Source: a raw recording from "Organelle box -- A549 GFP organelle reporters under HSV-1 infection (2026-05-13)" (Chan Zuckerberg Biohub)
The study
Live A549 human lung adenocarcinoma cells, each well carrying one of eight GFP-tagged organelle markers, are filmed uninfected or with mCherry-tagged herpes simplex virus 1 (HSV-1) at MOI 3, on a spinning-disk confocal.

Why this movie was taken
It is one of many fields in a systematic collection, not chosen for what it shows. With this marker there are 16 infected fields (C4) and 9 uninfected control fields (D4); fields of one well may overlap and are not independent replicates. Four panels show one field: top left, GFP-tagged EEA1 (early endosomes), a maximum projection that may not span the cells' whole depth; top right, label-free phase; bottom left, the virus's mCherry, which fills infected cells; bottom right, Hoechst (DNA). The last three are single planes. Eight frames, at 0, 3, 6, 9, 12, 15, 18 and 21 h after virus was added; cells can move, divide or detach unseen between frames. 0.352 µm per pixel. Fluorescence is reduced in size, with gamma 0.7 and fixed contrast; the brightest parts can saturate. Bleaching, drift and focus are not corrected.

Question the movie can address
Do the EEA1 signal, cell shape, nuclear DNA stain and viral mCherry change over 21 h after virus addition, and if so when and in which cells, compared with uninfected fields?

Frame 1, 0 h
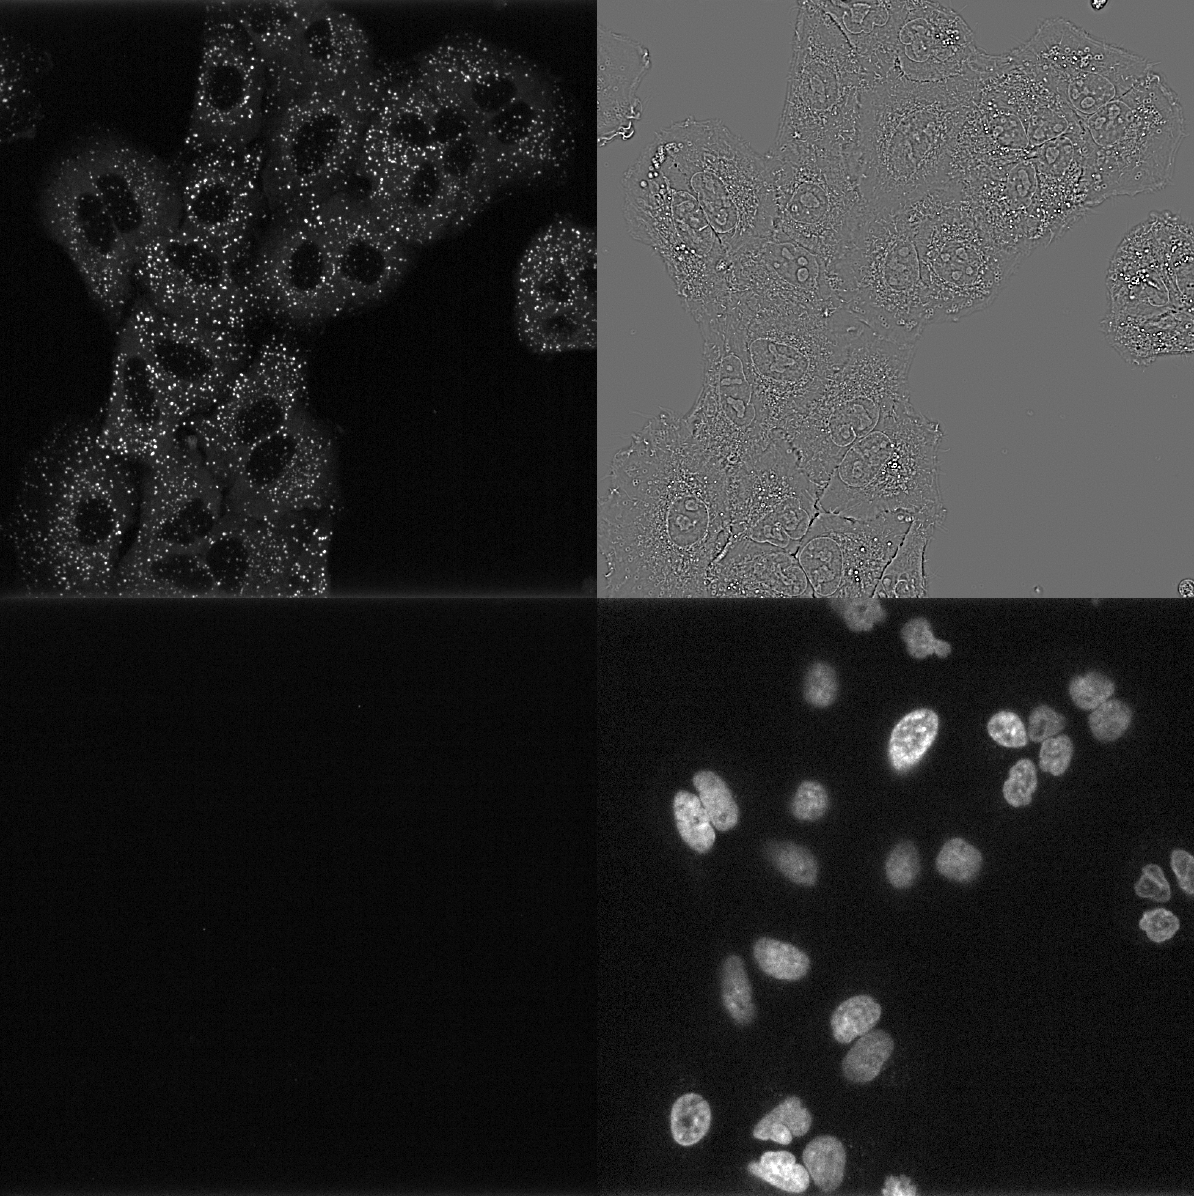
These A549 cells, lung carcinoma cells that keep an epithelial habit, grow as a flat, cohesive island with free edges, and each is running normal endocytic traffic. EEA1 is a tether: it binds Rab5 and the lipid PI3P on early endosomes and helps incoming vesicles fuse, while an unbound pool stays in the cytosol. Both pools show here, as hundreds of separate puncta spread through the cytoplasm over a dim haze that the nuclei exclude. Puncta brightness therefore reports recruitment to endosomes as well as the amount of tagged protein.

HSV-1 has just been added. From other work, it enters by fusion at the plasma membrane or after endocytosis, depending on the cell type, then delivers its DNA to the nucleus, where it transcribes and replicates. The experiment asks whether that programme alters endosomes, nuclei and cell shape.

No cell yet shows mCherry above background, as expected before viral genes are expressed; this cannot tell us which cells have taken up virus. Nuclei are mostly smooth ovals with textured chromatin and clear nucleoli. Some are lobed or clustered, notably in the compact, granular cell or small group apart from the island, so irregular and perhaps multinucleate cells predate any viral effect.

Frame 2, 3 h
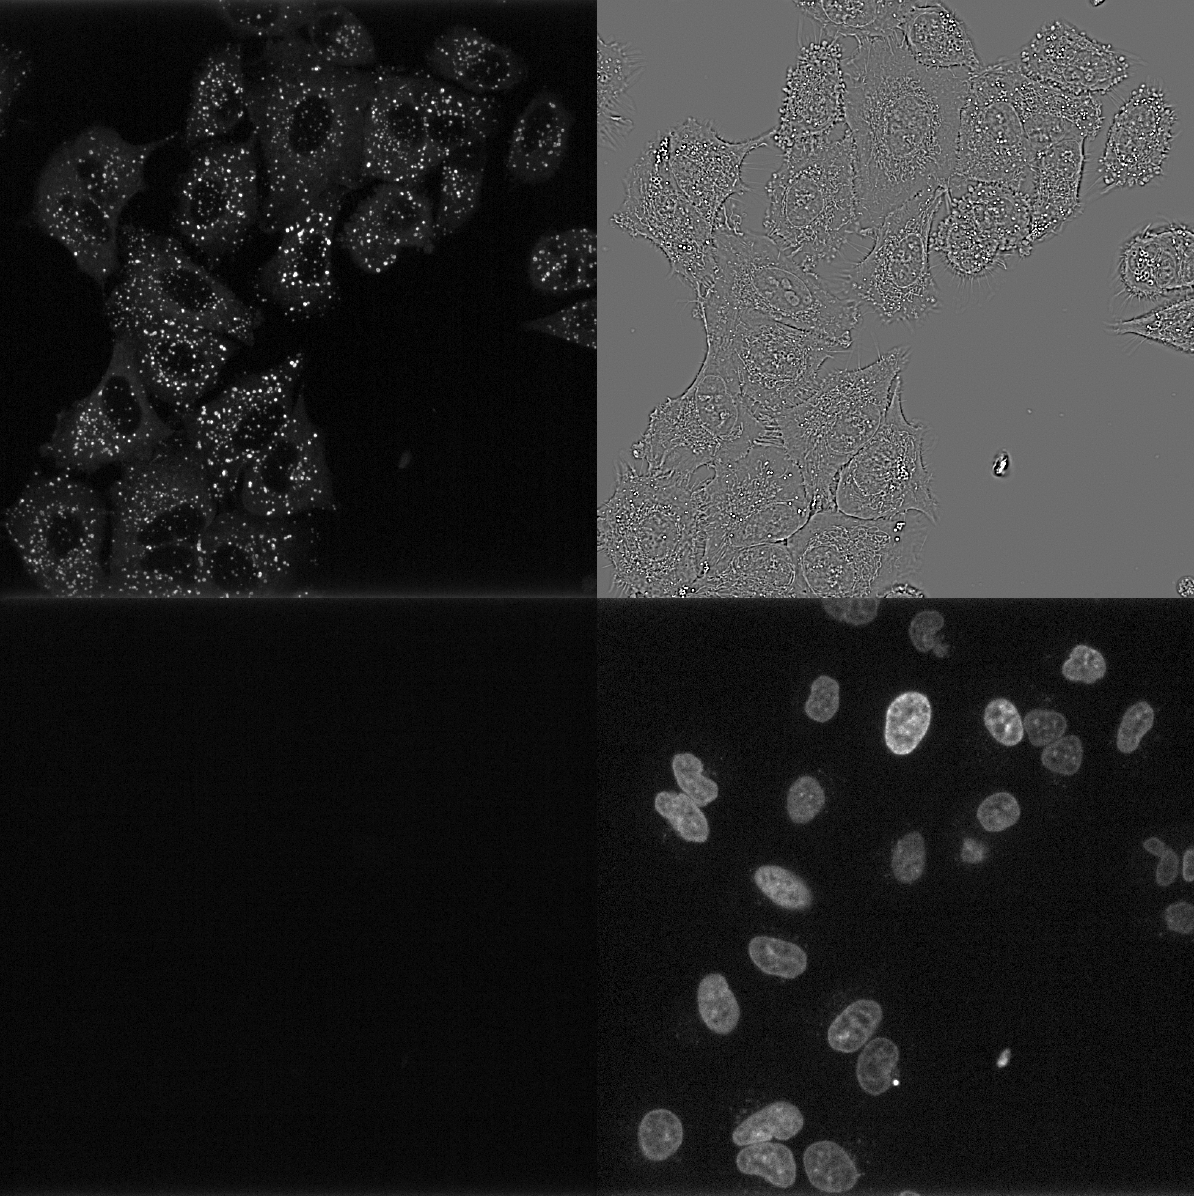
The cells have pulled in their spread margins and loosened from one another. Gaps now cut into the island, two cells at one end stand apart, and many margins are spiky, with fine fibres probably left attached to the substrate as the edge withdrew. Actomyosin contraction and weaker cell contacts could produce this. Uninfected cells in the control well keep spreading over the same 3 h, so routine filming alone does not explain it. Exposure to virus is the likelier trigger, although one well of each kind cannot exclude a difference in handling.

EEA1 puncta are fewer, about 1,400 against 1,970 at 0 h, and slightly brighter and coarser, most clearly in a cell at the free edge of the island's middle. Control counts change by only 5% or less. Endosomes may be fusing or clustering, although retraction also piles them up in the projection.

No cell yet shows mCherry, so these changes precede detectable reporter and cannot be assigned to infected cells. Nuclei keep nucleoli and textured chromatin. Their Hoechst has dimmed by about a third, but control nuclei dim by about a quarter and show rims as often, so neither is yet a sign of infection. The granular group to the side now shows at least two separate cells, so its clustered nuclei need not mean multinucleation.

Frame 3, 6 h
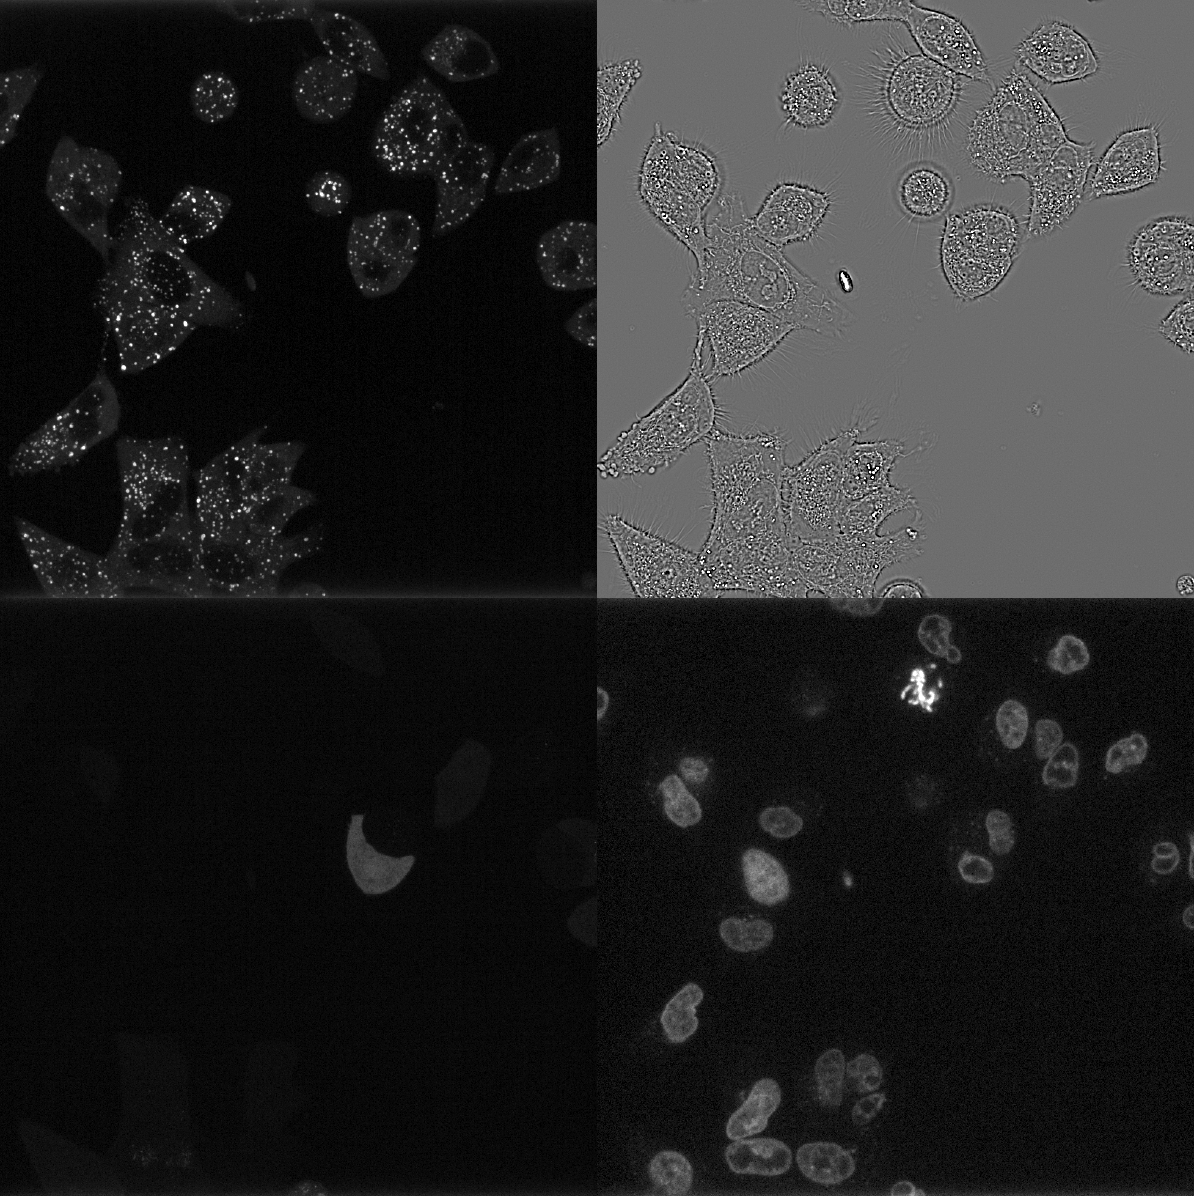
Viral gene expression has now become visible, and it is uneven. One cell fills with mCherry, and its crescent shape shows it wrapped around a dark neighbour, so what looks like one cell is two. Several others glow faintly, probably because they took up fewer genomes or began expression later. One of these faint cells, in the lower island, already holds clusters of tiny mCherry puncta.

In the brightest cell and some faint ones, Hoechst has moved to the nuclear rim and the interior has cleared. In other work, HSV-1 replication compartments push chromatin aside like this as they enlarge (PMC6832731).

The island has broken into small groups: cells now cover about 0.39 of the field against 0.60 at 3 h, while uninfected fields keep filling in. Two cells have rounded into balls without visible mCherry or condensed chromatin, so lost adhesion can precede detectable reporter. A third round cell, held by radial retraction fibres and still without mCherry, is in mitosis: its chromosomes are condensed and scattered, as in prometaphase.

EEA1 puncta persist in bright, faint and dark cells alike; packing from rounding prevents a clear comparison.

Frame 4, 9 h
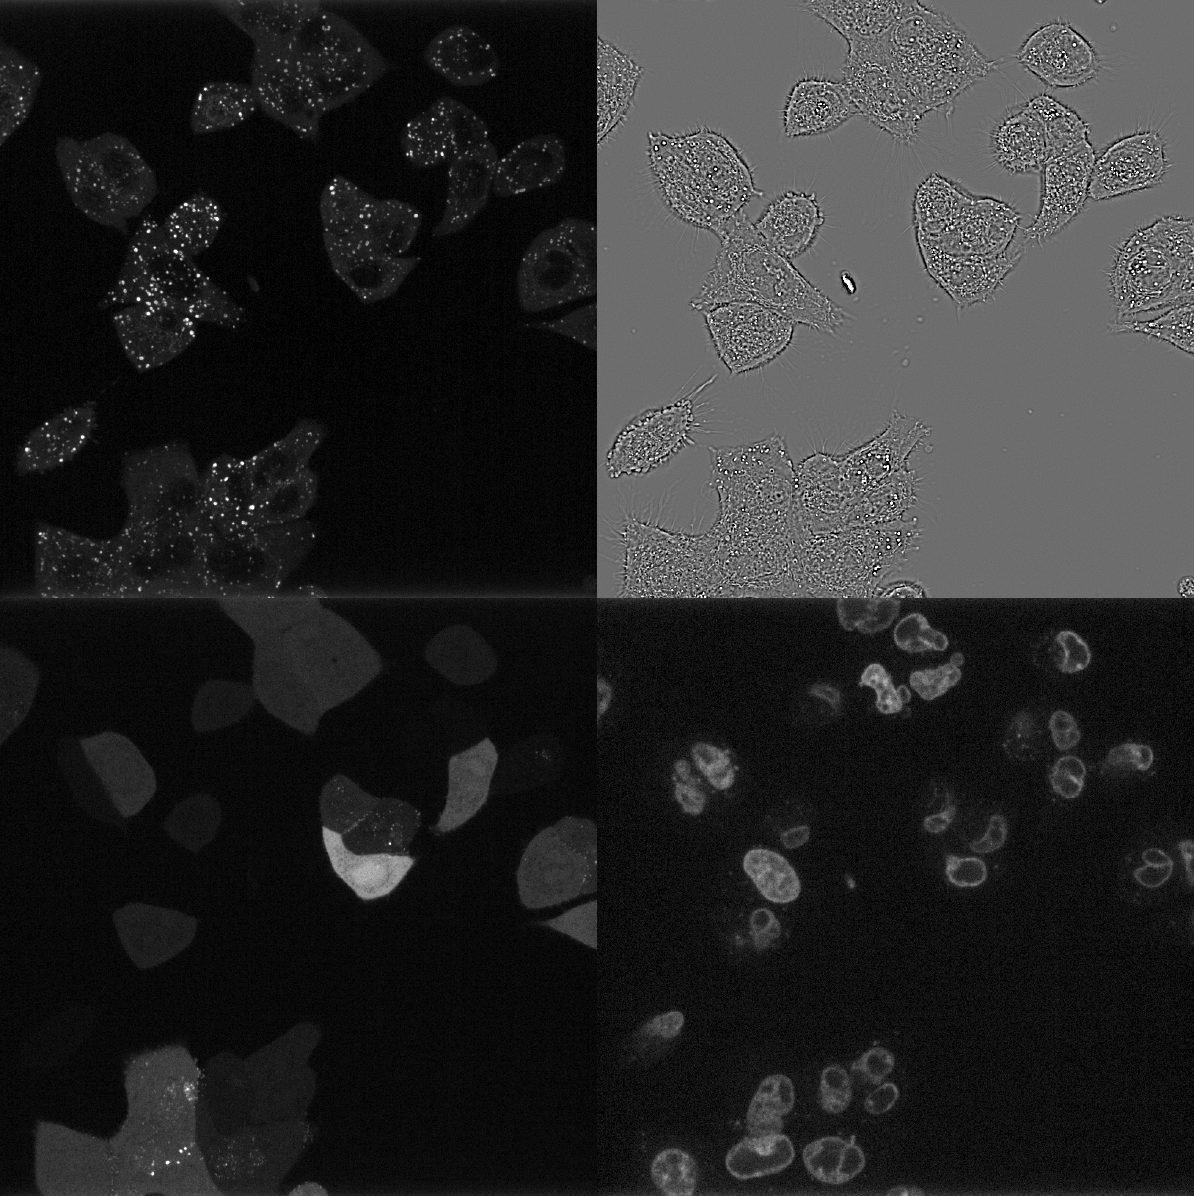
Viral gene expression has spread to most cells, still at unequal levels. The crescent cell is brighter, and mCherry now shows in its formerly dark neighbours, where mCherry puncta line their shared border. These could be virus-derived material at a cell contact, where HSV-1 is known to spread, or taken-up debris; without knowing what is tagged, I can't say.

Infected nuclei look more remodelled: many are Hoechst rings with thin septa, consistent with growing replication compartments. A large cell in the left-hand cluster stays almost mCherry-free and keeps textured chromatin.

The mitotic cell apparently divided, leaving two lobed nuclei in re-spread, mCherry-positive cytoplasm. The two balls seen at 6 h have also apparently flattened against neighbours, so their rounding was reversible, not death.

EEA1 puncta look dimmer and sparser in several mCherry-rich cells, including one in the lower island that had bright puncta at 6 h, but stay bright in the mCherry-poor cell. Endosomal recruitment may be falling, although spreading could contribute.

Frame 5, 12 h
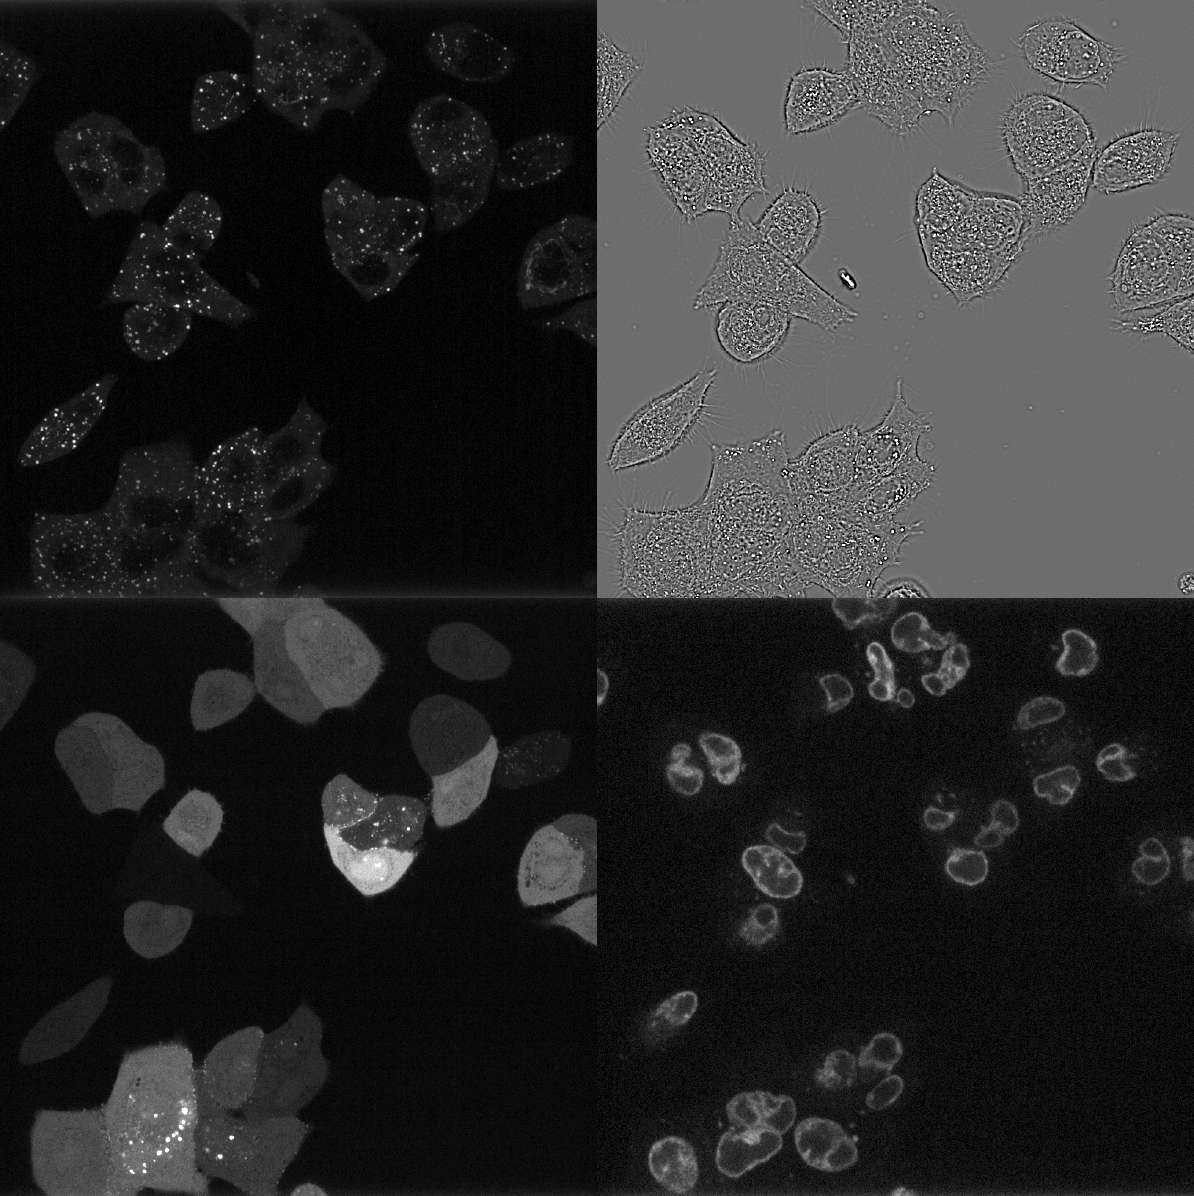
Viral gene expression is now accelerating across nearly every cell, though cells remain out of step. The small rounded cell beside the mCherry-poor cell went from faint to among the brighter ones in 3 h. Its large neighbour has itself begun to express: its mCherry, at background at 9 h, is now about twice background with sharp cell edges. Its chromatin has moved to the nuclear rim at the same time, leaving cleared patches. It is therefore very probably infected but late, a poor stand-in for an uninfected cell.

mCherry is richer in the nucleus than the cytoplasm of the crescent cell, as it already was at 9 h, and now in the large upper cell and part of the small rounded one, so the tagged protein enters or is held in nuclei. mCherry puncta have grown larger and brighter in the crescent cell's neighbours and the lower island, and the crescent cell's nucleus holds bright foci. Viral protein could be accumulating at assembly sites or in aggregates. EEA1 is no higher at these bodies than elsewhere in the cells, so they are probably not early endosomes.

EEA1 puncta have dimmed in the left cluster, including the mCherry-poor cell. Across this field they are down to about 29 per 1,000 µm² of cell, from about 69 at 0 h, whereas uninfected fields hold 67-80. Bleaching therefore cannot explain the loss; lower recruitment is the likelier cause, with focus and rounding contributing. Cells stay attached, so infection has not yet caused visible lysis.

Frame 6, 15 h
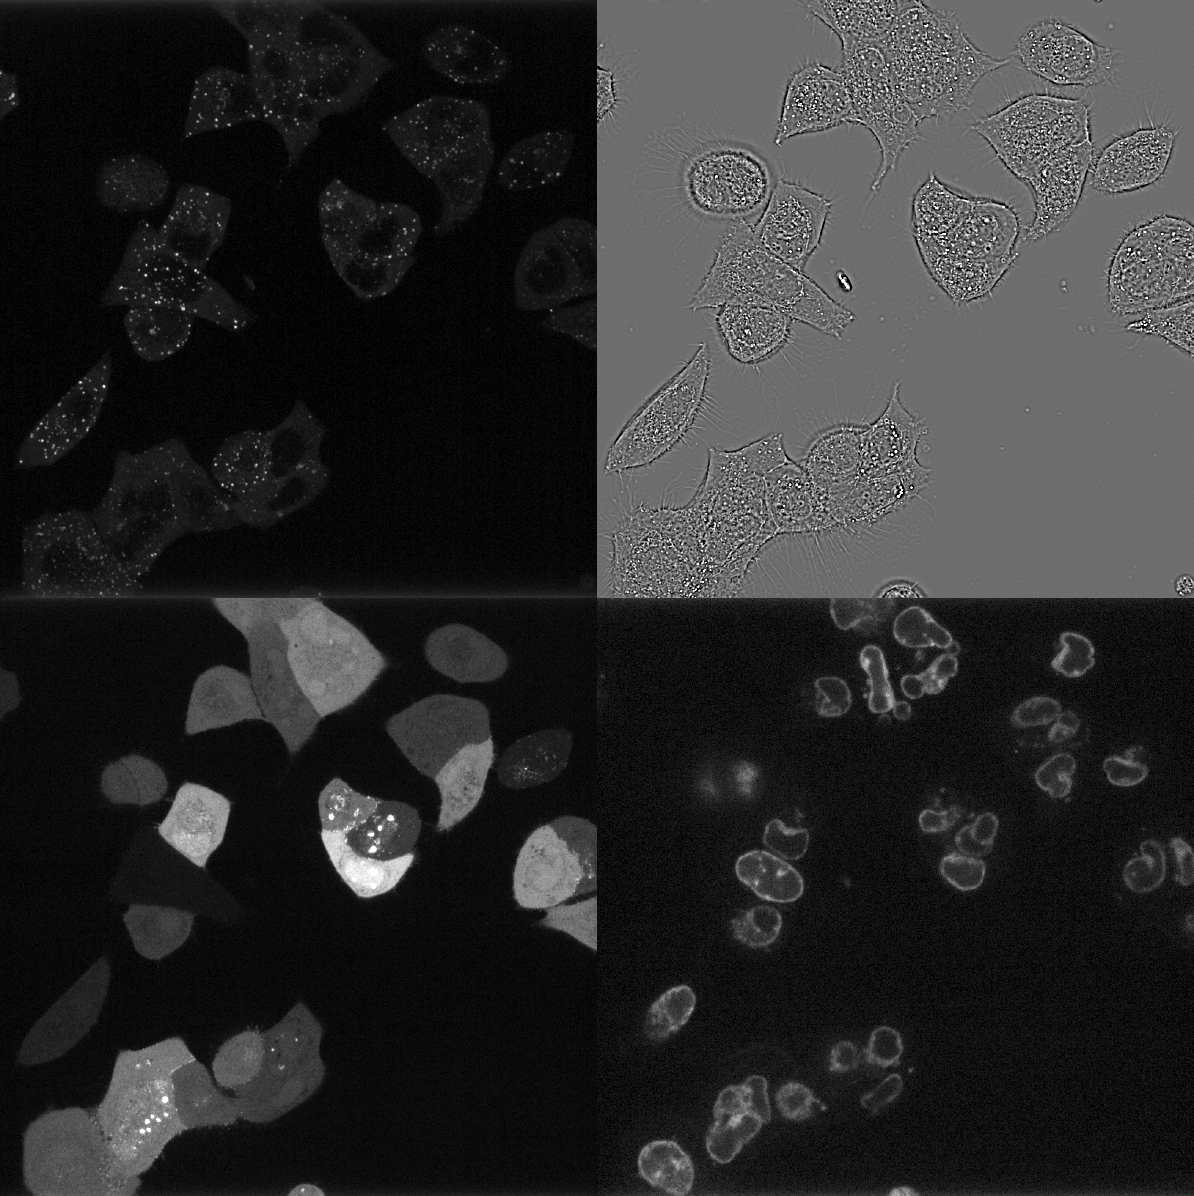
Infection is moving into a phase of changing cell adhesion, still cell by cell. The mCherry-positive pair at the upper left has detached most of its edges and rounded into one ball ringed by retraction fibres; a dark seam shows it is still two cells, not a fusion. Its Hoechst is blurred, probably because the nuclei rose out of the plane, so death can't be inferred. The lower island also draws together, leaving fine fibres along its withdrawn edge. Elsewhere the small cell beside the mCherry-poor one has spread and brightened, and the top group extends pointed processes.

The crescent cell's neighbours now hold fewer, larger mCherry bodies, as if smaller ones had merged or kept accumulating protein. The mCherry-poor cell's reporter has risen further, to nearly three times background. Its nucleus keeps its chromatin rim and cleared interior and is growing, from about 280 µm² at 9 h to about 355 µm², as expected if replication compartments are expanding inside it.

EEA1 puncta have faded in the top group and much of the lower island but persist in the mCherry-weak spindle cell and the left trio. Uninfected cells keep their puncta over the same 15 h, so bleaching is not the cause; reduced endosomal recruitment fits better, with focus adding to the patchiness.

